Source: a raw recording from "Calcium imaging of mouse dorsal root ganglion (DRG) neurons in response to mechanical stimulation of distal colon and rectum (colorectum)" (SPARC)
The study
The authors remove mouse colorectum with its spinal nerves and dorsal root ganglia (DRG, T12 to S1), keep them in 32–34°C Krebs solution, stimulate the colorectum mechanically, then chemically, and image the sensory neurons to learn which respond and where they lie.

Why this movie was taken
It is one of many, collected to survey colorectal afferents across ganglia. It shows the L6 ganglion of mouse 20201009 (saline group; sex and age not given) during graded colorectal distension (steps from 15 to 60 mmHg, read from the file name). VGLUT2 sensory neurons express GCaMP6f, brighter when calcium rises; only a small share of a ganglion's neurons serve the colon. Widefield. Left: fluorescence, reduced in size. Right: same field, aligned, each spot's rise over its baseline relative to its surroundings (black none, white 13%), lightly smoothed in space and time. The right panel hides field-wide changes; focus shifts, movement or debris can light it up, and rings or crescents are probably dust. One frame in 7 of 1225 was kept (175 frames), so brief events can be missed. Stimulus onsets, frame times and scale are not recorded; complete recordings in this series last about 30–35 s.

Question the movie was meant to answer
Do any neurons in this ganglion change calcium during colorectal distension, and if so which, when and for how long?

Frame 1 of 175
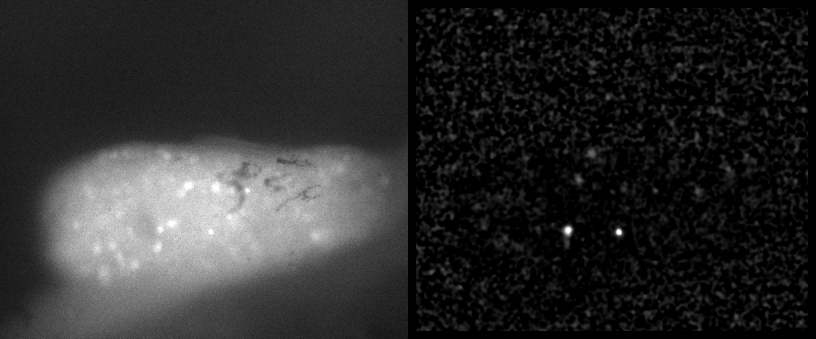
The L6 dorsal root ganglion houses the cell bodies of sensory neurons, each with one axon that splits toward the periphery and the spinal cord. L6 supplies the pelvic nerve, and a small minority of its neurons end in the colorectum. When distension stretches the wall, mechanically gated channels in those endings depolarise them; spikes travel to the ganglion and can invade the soma, opening voltage-gated calcium channels. GCaMP6f reports that calcium entry, rising quickly and fading over some hundreds of milliseconds or longer as calcium is cleared. Graded pressure should therefore show which afferents are recruited, and whether they fire briefly or throughout.

The ganglion's VGLUT2 neurons now show scattered bright somata over a diffuse glow from out-of-focus tissue; the dark branching marks near one edge are probably pigment or vessels on the capsule. Resting brightness alone reflects indicator level and depth as well as calcium. Two compact somata in the mid-ganglion, however, already stand well above their own baselines, one with a weaker signal beside it from an adjacent cell or process, and two fainter spots lie nearer the upper margin. Most neurons are quiet. With stimulus onset unknown, the two could be spontaneously active, recovering from earlier firing, or already responding to distension.

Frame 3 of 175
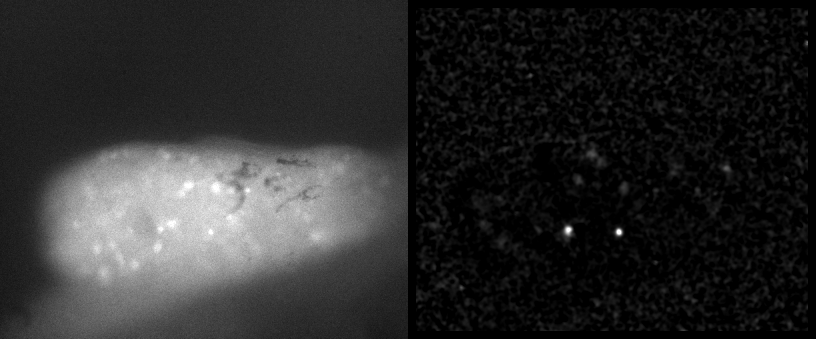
The same two mid-ganglion neurons keep their calcium raised, with no clear decline over this interval, which at the usual recording length is only about 0.4 s. A single spike's GCaMP6f signal would probably begin to fade in that time, so continued firing is plausible. Slow calcium clearance from a large sensory soma after an earlier burst would look much the same. Each signal sits on a compact soma in the raw fluorescence, which favours cellular calcium over dust. The weak signal beside one of them has dimmed, too slightly to count as a separate cell's response.

No other neuron is clearly recruited. Faint patches persist near the upper margin, one of them over a brightly labelled soma and another near the dark capsule marks. They are weak enough to come from slight tissue movement or out-of-focus cells. Activity thus remains confined to very few neurons, as expected if few afferents are engaged, but nothing yet ties it to distension.

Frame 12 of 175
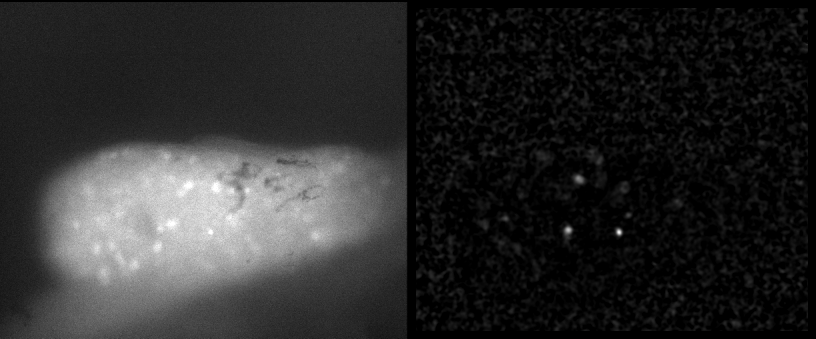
The two mid-ganglion neurons are now losing calcium. Both hold near their earlier level at first, then dim over the second half of this interval, roughly 1–1.5 s at the usual recording length, without returning to baseline. That fall weakens the case for firing at a constant rate. It fits a burst from before the recording began, with calcium slowly pumped out or taken up by mitochondria, or a falling spike rate. Uneven bleaching is less likely, since equally bright neighbours show no such excess.

A third cell, beyond the dark capsule marks, makes a brief transient: its calcium rises from a faint level, peaks and is nearly gone within about a second, as a few spikes might produce. The ganglion then moves by about a quarter of a soma's width and stays displaced, perhaps because the stretching colorectum tugs on its nerve. As it moves, a patch in the upper mid-ganglion strengthens for about half a second. It is as broad as a soma and lies off the brightest ones, so it could be a deeper or dimly labelled neuron.

If the displacement marks a pressure step, only this last cell rises with it, and a spontaneous burst could look the same.

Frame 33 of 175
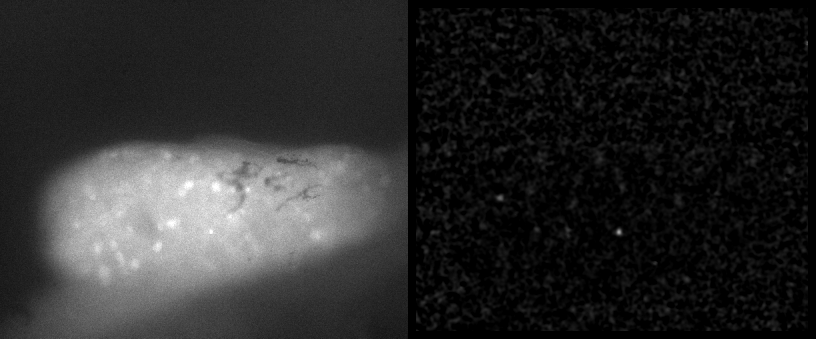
Calcium loss dominates this interval, about 4 s at the usual recording length, while the ganglion stays slightly displaced until it springs back in the last 0.4 s or so. If the displacement marks a held distension, no neuron sustains a rise with it. One of the two mid-ganglion neurons, the one nearer the ganglion's blunt end, declines slowly and is almost lost by the end. The upper mid-ganglion patch peaks early and fades within roughly a second, like a short burst. A broader patch near the upper margin lingers, then vanishes as the ganglion returns, so movement may contribute to its loss.

The second mid-ganglion spot falls more slowly and stays raised. Somatic GCaMP6f usually recovers within 1–2 s after spiking in this kind of preparation (PMC6513768), so so slow a fall suggests firing that wanes rather than clearance alone. The spot is smaller and sharper than most labelled somata, however, so my earlier reading of it as a soma was too firm.

Near the blunt end, a spot close to a labelled soma flickers, then brightens within about half a second. This is probably a spike-driven transient, though it coincides with the ganglion's return. Distension remains unproven as a cause.

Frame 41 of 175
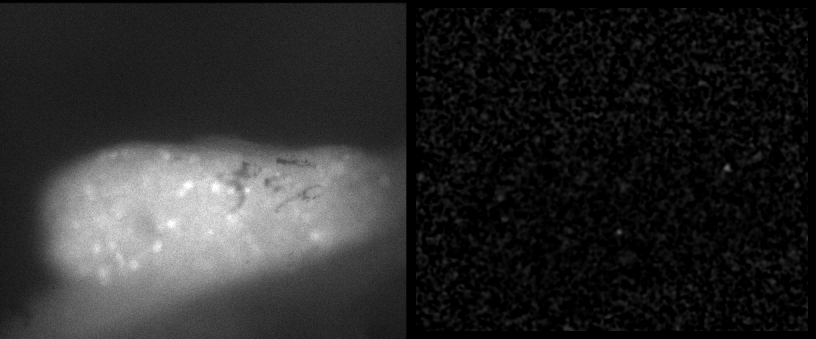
The spot close to a labelled soma near the blunt end holds raised calcium for about a second, at the usual recording length, then falls to about half its peak. Its signal dips and recovers once before that fall, which could reflect two short groups of spikes with partial calcium clearance between them. The ganglion lies still through the dip, which strengthens the case for a real transient. It peaks while the tissue is in its rest position, so distension is not an obvious cause.

The small mid-ganglion spot keeps dimming with no renewed rise, fitting waning activity better than continued firing.

At the end, the cell beyond the dark capsule marks lights again, at the place where it made a brief transient earlier. The ganglion shifts at the same moment, by nearly half a soma's width, and a dark mark sliding off bright tissue could give the same signal. However, the cell also lit while the ganglion was at rest, so renewed firing is more likely. The shift might be colorectal distension tugging on the nerve, though this is a guess. No group of neurons is recruited with it.

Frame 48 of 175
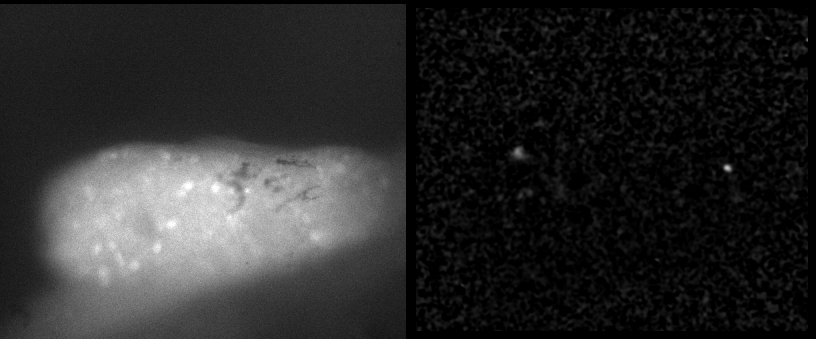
A neuron near the upper margin, toward the blunt end, is probably beginning to fire, with calcium entering its soma faster than it is cleared. Its signal emerges from background within about half a second of the ganglion's shift and climbs steadily for about a second at the usual recording length, still rising at the end. That ramp suggests repeated spikes adding calcium rather than a single one. It lies by a faintly labelled soma, but its uneven, tailed outline could also come from out-of-focus cells at the margin. The ganglion now stays displaced, so if colorectal stretch is pulling on it, this cell is a candidate responder.

The cell beyond the dark capsule marks keeps its calcium raised for over a second, dimming once and recovering. The ganglion holds still meanwhile, so a pigment edge moving back and forth does not explain the change, and repeated firing is the better reading. The small mid-ganglion spot has almost faded into background.

Weak flickers near the blunt end stay too faint to count. One or two possible responders fit sparse colorectal innervation, but equally fit spontaneous firing.

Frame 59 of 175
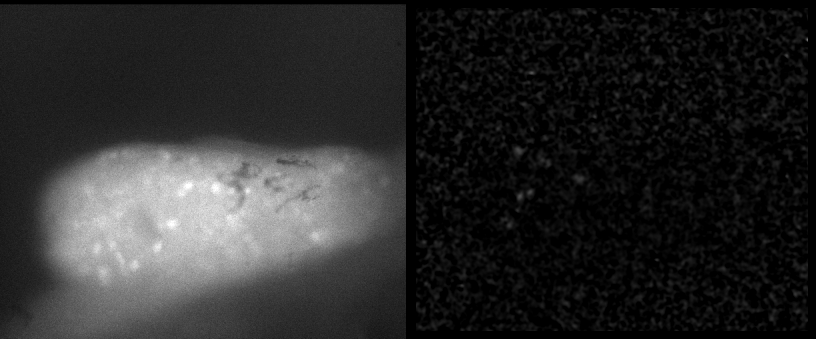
The likely responder near the upper margin loses its signal instead of building on its ramp, but does not fall silent. It drops within about 0.6 s at the usual recording length, then recovers to roughly half its peak and stays there for much of the interval. Calcium clearance after a short burst, then a lower rate of firing, could produce this. The cell beyond the dark capsule marks begins to dim at almost the same time and is nearly lost within about a second, as if its own burst had ended.

A patch in the upper mid-ganglion makes two brief rises, at the place where a short burst was seen earlier. One rise comes as the margin signal dips, but the second comes while that signal is still present, so the two do not simply alternate. The ganglion remains displaced but nearly motionless throughout, which makes tissue movement a poor explanation for these changes. Small focus changes cannot be excluded for signals this weak.

If the held displacement reflects a held distension, the margin cell keeps company with it at a declining level. The stimulus is not recorded, so that link remains a guess.

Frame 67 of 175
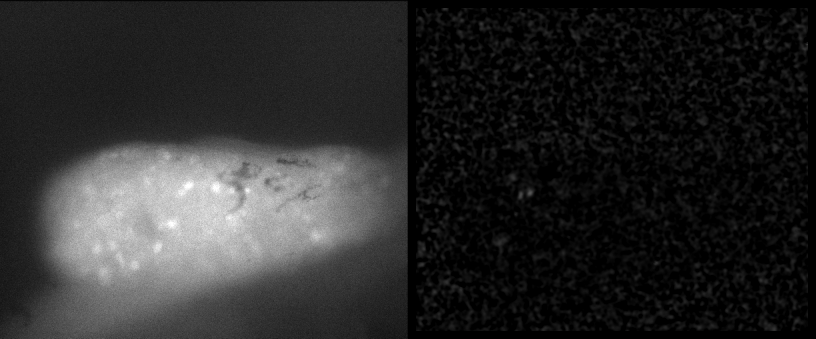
The upper-margin neuron's weak signal lasts for most of this interval, about 1.5 s at the usual recording length, then disappears as the ganglion springs back to its rest position. Its raised calcium has therefore roughly matched the time the ganglion was held displaced. A stretch-sensitive afferent falling silent as distension ends would do this, though out-of-focus tissue at the margin settling back could mimic it.

A close pair of weak spots between the mid-ganglion and blunt end persists. They start separate, blur together while a third spot appears beside them, then separate again with the other member brighter. They lack a bright labelled soma beneath. Deeper or dimly labelled cells could contribute, although signals this faint are easily reshaped by noise or a slight change of focus.

The patch in the upper mid-ganglion fades earlier, while the ganglion is still displaced, so calcium clearance after another short burst explains it better than movement. A faint spot emerging at the end near a labelled soma at the blunt end is too brief to call firing. Most VGLUT2 neurons remain quiet, and no strong or widespread recruitment is evident.

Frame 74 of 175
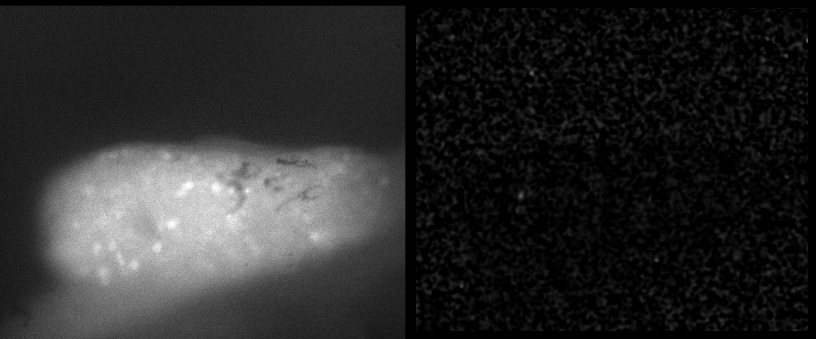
No neuron is clearly recruited, although the ganglion starts to move again late in this interval, about 1.3 s at the usual recording length. The alignment has to correct a growing displacement over the last two frames, in the same direction as the two smaller shifts before it. Repeated pulls that grow in size are what graded steps of colorectal distension might produce through the nerve, although no pressure record is available to confirm it.

The weak signal over a labelled soma at the blunt end fades within about 0.4 s, too briefly and faintly to establish firing. Of the close pair, one member fades while the other almost vanishes, then returns and strengthens. This return begins before the obvious displacement and keeps its place in the tissue, so a deep or dimly labelled neuron taking up calcium is now somewhat more plausible than I suggested. Still, no bright soma lies beneath it, and tiny specks lighting up outside the ganglion at the end show that movement now creates false signals.

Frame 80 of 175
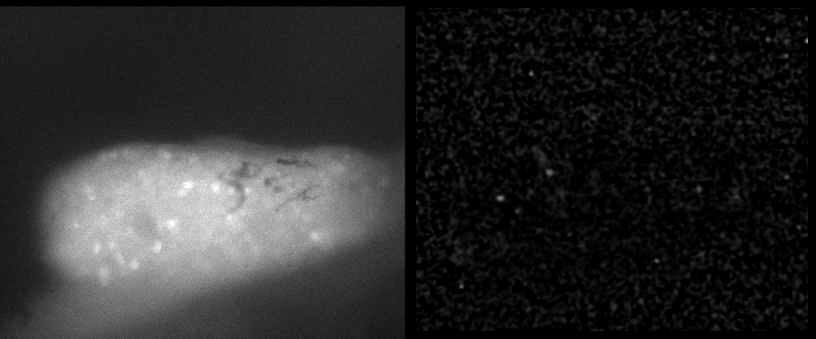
Three neurons may be starting to take up calcium, the best hint yet of shared recruitment. One compact signal appears in the upper part of the ganglion and climbs steeply over the last 0.4 s or so at the usual recording length. A second follows within about 0.2 s nearer the blunt end, close to a faintly labelled soma, and is still strengthening. A third is just emerging among the dark capsule marks. All hold their places as they brighten, as somata would if spikes were adding calcium faster than it is cleared. They follow the start of the ganglion's displacement by about a second or less, so stretch-activated colorectal afferents are possible.

The ganglion has already reached its new position when the steep rises begin, and bright labelled somata keep their contrast, so a focus change explains them poorly. Specks outside the ganglion stay lit because they do not move with it, which shows what displacement alone can produce. A broad, ill-defined patch beside the first signal still looks more like out-of-focus tissue than a firing cell.

The close pair's stronger member fades early, so its renewed rise was short. Whether the new signals outlast the displacement will help show what drives them.

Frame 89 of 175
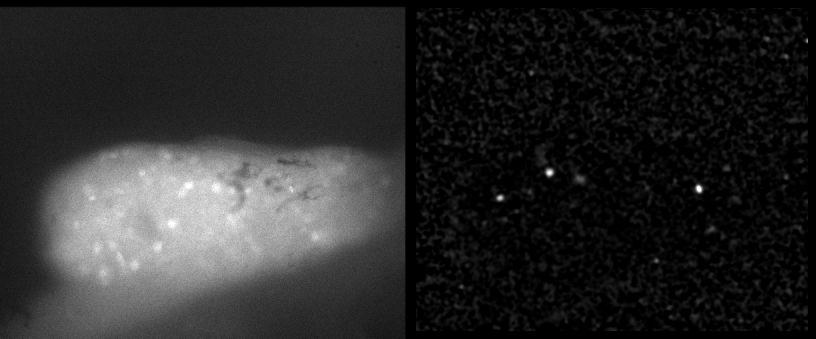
Three neurons are now accumulating calcium together, the clearest recruitment so far. The upper-ganglion cell climbs for well over a second at the usual recording length, then stays high. A cell among the dark capsule marks rises from near background almost in parallel. Each now appears as a distinct bright spot in the raw fluorescence where little stood out before, so sliding pigment alone is a poor explanation. The cell nearer the blunt end brightens early, then rises more slowly to a lower level, as if firing more weakly or adapting.

These signals strengthen in place while the ganglion is held in its displaced position and specks outside it barely change, which argues against movement. Rises this long suggest repeated spikes adding calcium faster than it is cleared. A hazier signal emerging later beside the upper cell lies where short bursts were seen before, so it could be a deeper neuron firing again. The cell beyond the capsule marks also begins to light at the end.

Near-simultaneous recruitment of so few cells, soon after the ganglion was displaced, fits stretch-sensitive colorectal afferents. The pressure was not recorded, so that link stays inferred.

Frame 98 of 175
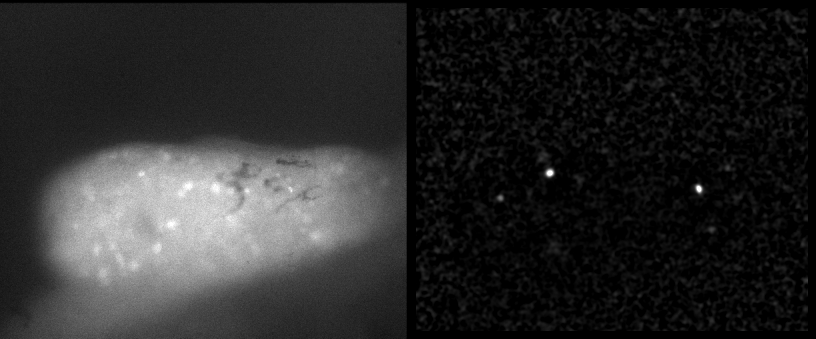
Two neurons keep their calcium high while the third loses it, so the recruited cells now separate by duration. The upper-ganglion cell and the one among the capsule marks stay strong throughout, about 1.6 s at the usual recording length. That makes three seconds or so of raised calcium, which suggests continued spiking, as a slowly adapting stretch afferent would show. Their raw fluorescence is also level or slightly rising, so the display limit is not hiding a large decline.

The cell nearer the blunt end holds a steady level, then falls to about half within the last half second, as the ganglion springs back to near its rest position. If the return marks the release of pressure, this cell stops firing with it and clears its calcium. Specks outside the ganglion vanish at the same moment because the displacement that revealed them has ended. The other two survive the return unchanged, so they are neither movement artefacts nor cells that fall silent at once when the pull is released.

The cell beyond the capsule marks makes another short rise and fall. The hazy signal beside the upper cell fluctuates and fades too, like its earlier brief bursts.

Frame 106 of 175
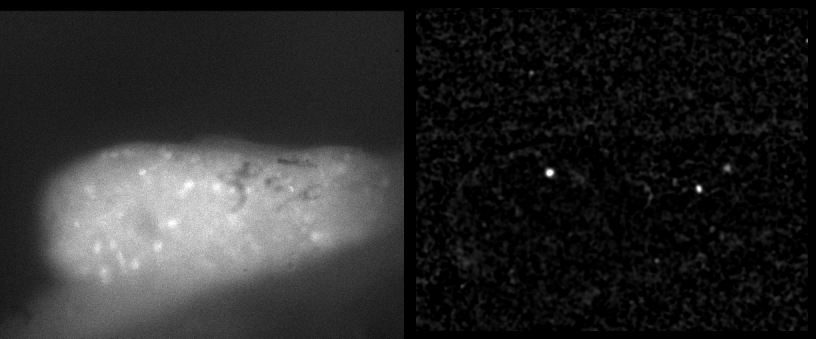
The two sustained responders begin to diverge: the upper-ganglion neuron keeps its calcium high, while the one among the capsule marks is starting to decline. Its signal falls gradually by about a fifth, over about 1.5 s at the usual recording length, but remains strong. The ganglion lies near its rest position for most of this time. A stretch-sensitive afferent slowing after the pull is released, so that clearance overtakes calcium entry, could decline like this. The upper neuron's persistence means that its firing does not depend only on the pull.

The cell nearer the blunt end holds about half its earlier level for most of this time, then loses it over the last half second. This tail fits slow clearance or a few late spikes, so its fade was more gradual than my last note implied.

The cell beyond the capsule marks, toward the tapered end, brightens again before the ganglion moves and persists. Its repeated rises at one place, with the tissue displaced or at rest, favour a firing neuron over a pigment edge. At the end the ganglion shifts further than before, by more than a soma's width, and its margin lights faintly, a sign of imperfect alignment. A pressure change may be pulling the nerve, but no new volley accompanies it yet.

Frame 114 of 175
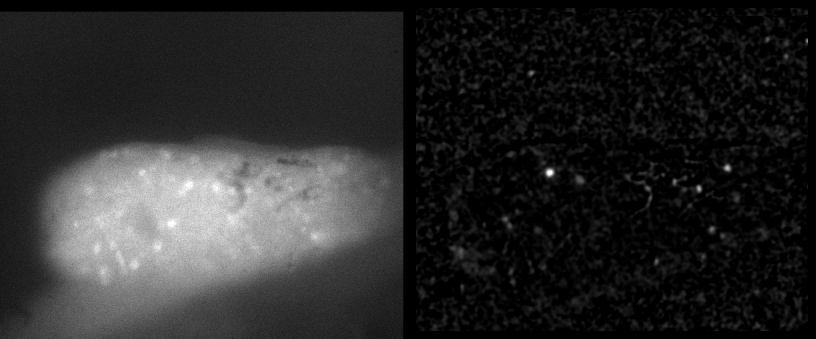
The two sustained responders now clearly separate. The upper-ganglion neuron holds its calcium high, about seven seconds after it began to rise at the usual recording length, while the one among the capsule marks falls to roughly half its earlier peak, wavering as it goes. The first probably keeps spiking, as a slowly adapting afferent would. The second has probably slowed its firing. The ganglion is held at its largest displacement yet, and some labelled somata lose a little contrast, so defocus may add to this loss but is too small to explain it. Branching lines now trace the dark capsule marks, showing imperfect alignment there.

The cell beyond the capsule marks, toward the tapered end, dims and brightens about twice while the displacement hardly changes. Intermittent spiking explains that better than a shifting pigment edge. A compact but weak signal beside the upper neuron flares at the start and again late on. It lies where the hazy signal appeared before, which supports a deeper neuron firing in short bursts.

If this largest pull marks the strongest distension, it does not re-excite the cell nearer the blunt end, and no new group of neurons is clearly recruited.

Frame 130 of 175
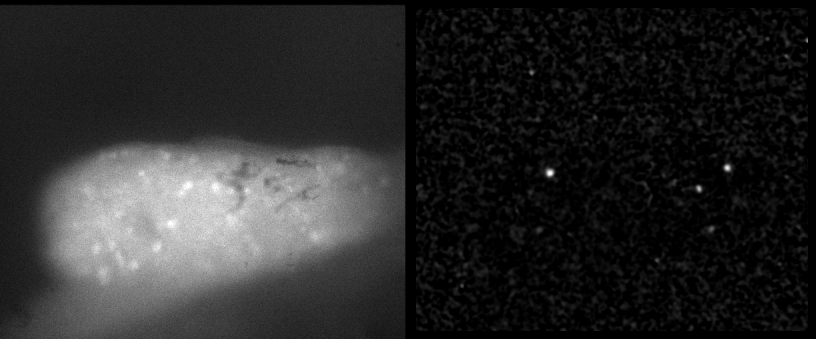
The upper-ganglion neuron is still holding its calcium high, about ten seconds after it began to rise at the usual recording length. Its signal stays near its maximum for almost 3 s and contracts only slightly in the last frames, so this is still best explained by continued spiking in a slowly adapting cell. Clearance may now be starting to outpace entry, as the ganglion springs back.

As it does, the branching lines and lit margin largely vanish, which confirms they came from displacement. Two compact spots by the capsule marks nevertheless remain. The one toward the tapered end nearly disappears, returns, dims and brightens again. It does most of this while the displacement is steady, so intermittent firing is more likely than movement hiding a steady signal. The cell among the capsule marks holds at about half its peak with small dips and recoveries. A weaker spot nearer the lower margin has climbed gradually and begins to fade at the return, so it could be another modest responder, although it is close to the size of the alignment artefacts.

The compact signal beside the upper neuron fades within about a second, like its earlier bursts. The cell nearer the blunt end makes one small rise, but no new volley appears.

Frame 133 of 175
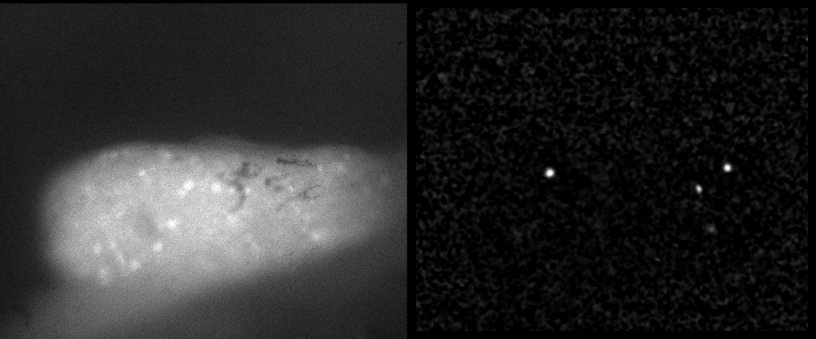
The neuron beyond the capsule marks, nearer the tapered end, is taking up calcium again. Its compact signal strengthens in place over about 0.6 s at the usual recording length, mostly in the second half. The branching lines and the specks outside the ganglion fade meanwhile, so displacement is waning as this signal grows. That favours renewed spiking over a pigment edge sliding, although a cell settling back into focus could still add to the rise. A rise this soon after the pull is released is not what a simple stretch response would do.

The cell among the capsule marks, recruited earlier together with the upper neuron, holds a roughly steady, weaker level with a slight gain. Its survival in quieter tissue fits a neuron still firing at a reduced rate.

The upper-ganglion neuron stays high, so the slight contraction noted earlier was not the start of a clear decline. A faint, diffuse signal toward the lower margin only flickers. No further neurons are recruited.

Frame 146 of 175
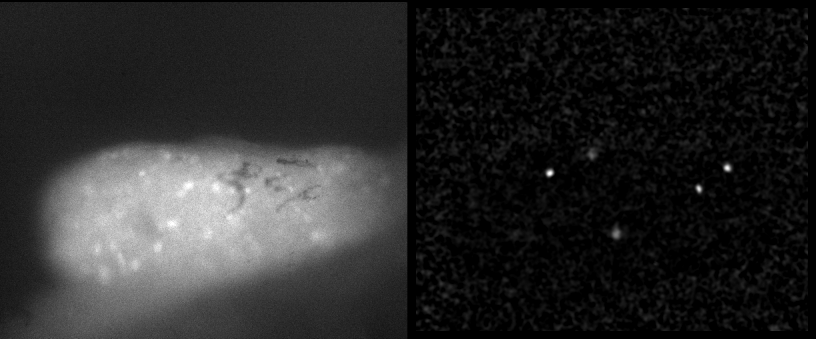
Two further neurons are probably being recruited. Softer, broader signals emerge together in the middle of this interval of roughly 2.4 s at the usual recording length, one near the upper margin and one in the lower mid-ganglion. Both then hold their places, each close to a moderately labelled soma, and both strengthen. Specks outside the ganglion stay dark and the tissue barely moves, so spike-driven calcium entry is more plausible than displacement. The ganglion returned to near its rest position about 2 s before they became clear, so a higher pressure step is an unlikely trigger. A delayed effect of the earlier stretch, colorectal contraction or spontaneous firing are all possible. The upper-margin cell lies where a fading signal was visible at the start.

The cell beyond the capsule marks, nearer the tapered end, holds, drops sharply midway, then partly recovers, as a pause in firing might allow. The one among the capsule marks stays raised and steady.

The upper-ganglion signal has persisted for about 13 s. It and the capsule-mark spots are smaller and sharper than the new signals, but they kept their places in the tissue through movements of more than a soma's width. That makes drifting particles unlikely, and small cells near the surface fit better.

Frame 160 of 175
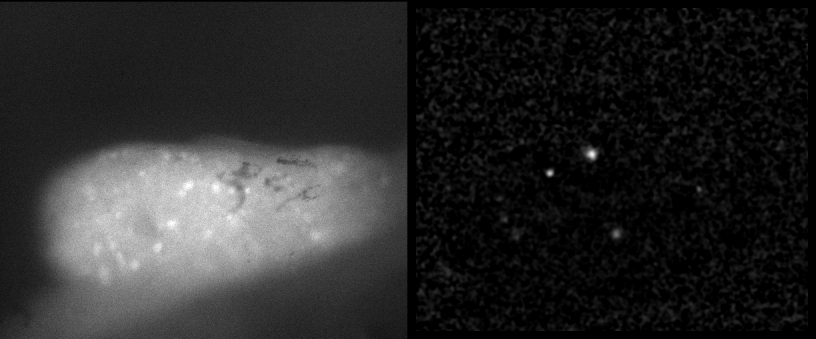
The neuron near the upper margin is now the clearest example of calcium entering a soma: its signal climbs steadily for about 1.6 s at the usual recording length, then rises only slowly. Spikes arriving faster than the soma clears calcium, followed by a balance between entry and clearance, would produce this. The signal keeps its place with a bright core and soft halo, as a soma in scattering tissue would. Its partner in the lower mid-ganglion peaks early, dips and recovers at a weaker level, so it probably fires less. The ganglion lies near rest and hardly moves, so nothing shows that either cell is being stretched through its ending now.

The cell beyond the capsule marks, nearer the tapered end, stays strong at first, then disappears over a second or so, as expected if firing stops and calcium is cleared. The cell among the capsule marks fades more gradually, which suggests a declining spike rate. Neither loss is accompanied by a shift of the ganglion, so defocus is a weak explanation. The upper-ganglion neuron persists, reduced by about a third. Two faint spots toward the blunt end are too weak and late to count.

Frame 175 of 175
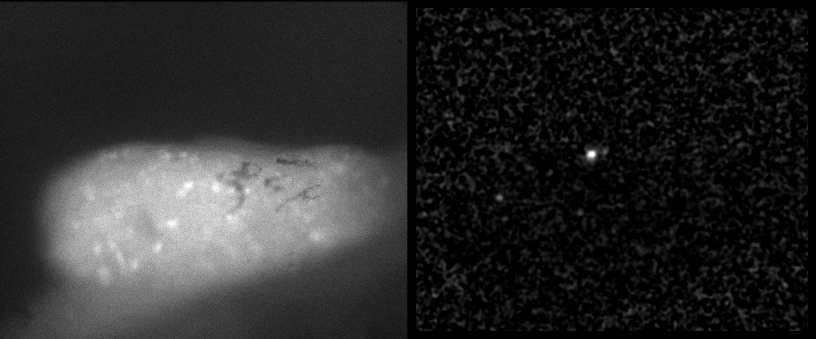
The neuron near the upper margin keeps its calcium high to the end, about seven seconds after its rise began at the usual recording length. Its core even strengthens slightly while the ganglion stays still, so sustained spiking is the best reading. Its recovery is not recorded.

The lower mid-ganglion partner fades to background over about 1.5–2 s, so its response was shorter and weaker. The signal among the capsule marks is lost too. The upper-ganglion neuron finally declines, smoothly over nearly 3 s, to a trace. Somatic GCaMP6f usually recovers within 1–2 s after spiking in this kind of preparation (PMC6513768), so this longer fall suggests firing that tapers off rather than stops at once.

Near the blunt end, the cell that rose during an earlier displacement builds again late, too near the end to follow.

Overall, a few VGLUT2 neurons probably changed calcium. Three rose together while the ganglion was held displaced, which fits sparse colorectal afferents recruited by stretch. The two late cells rose only after the ganglion had returned to rest, so they are less likely to be simple stretch responses. Without a pressure record, spontaneous activity remains possible for any of them.

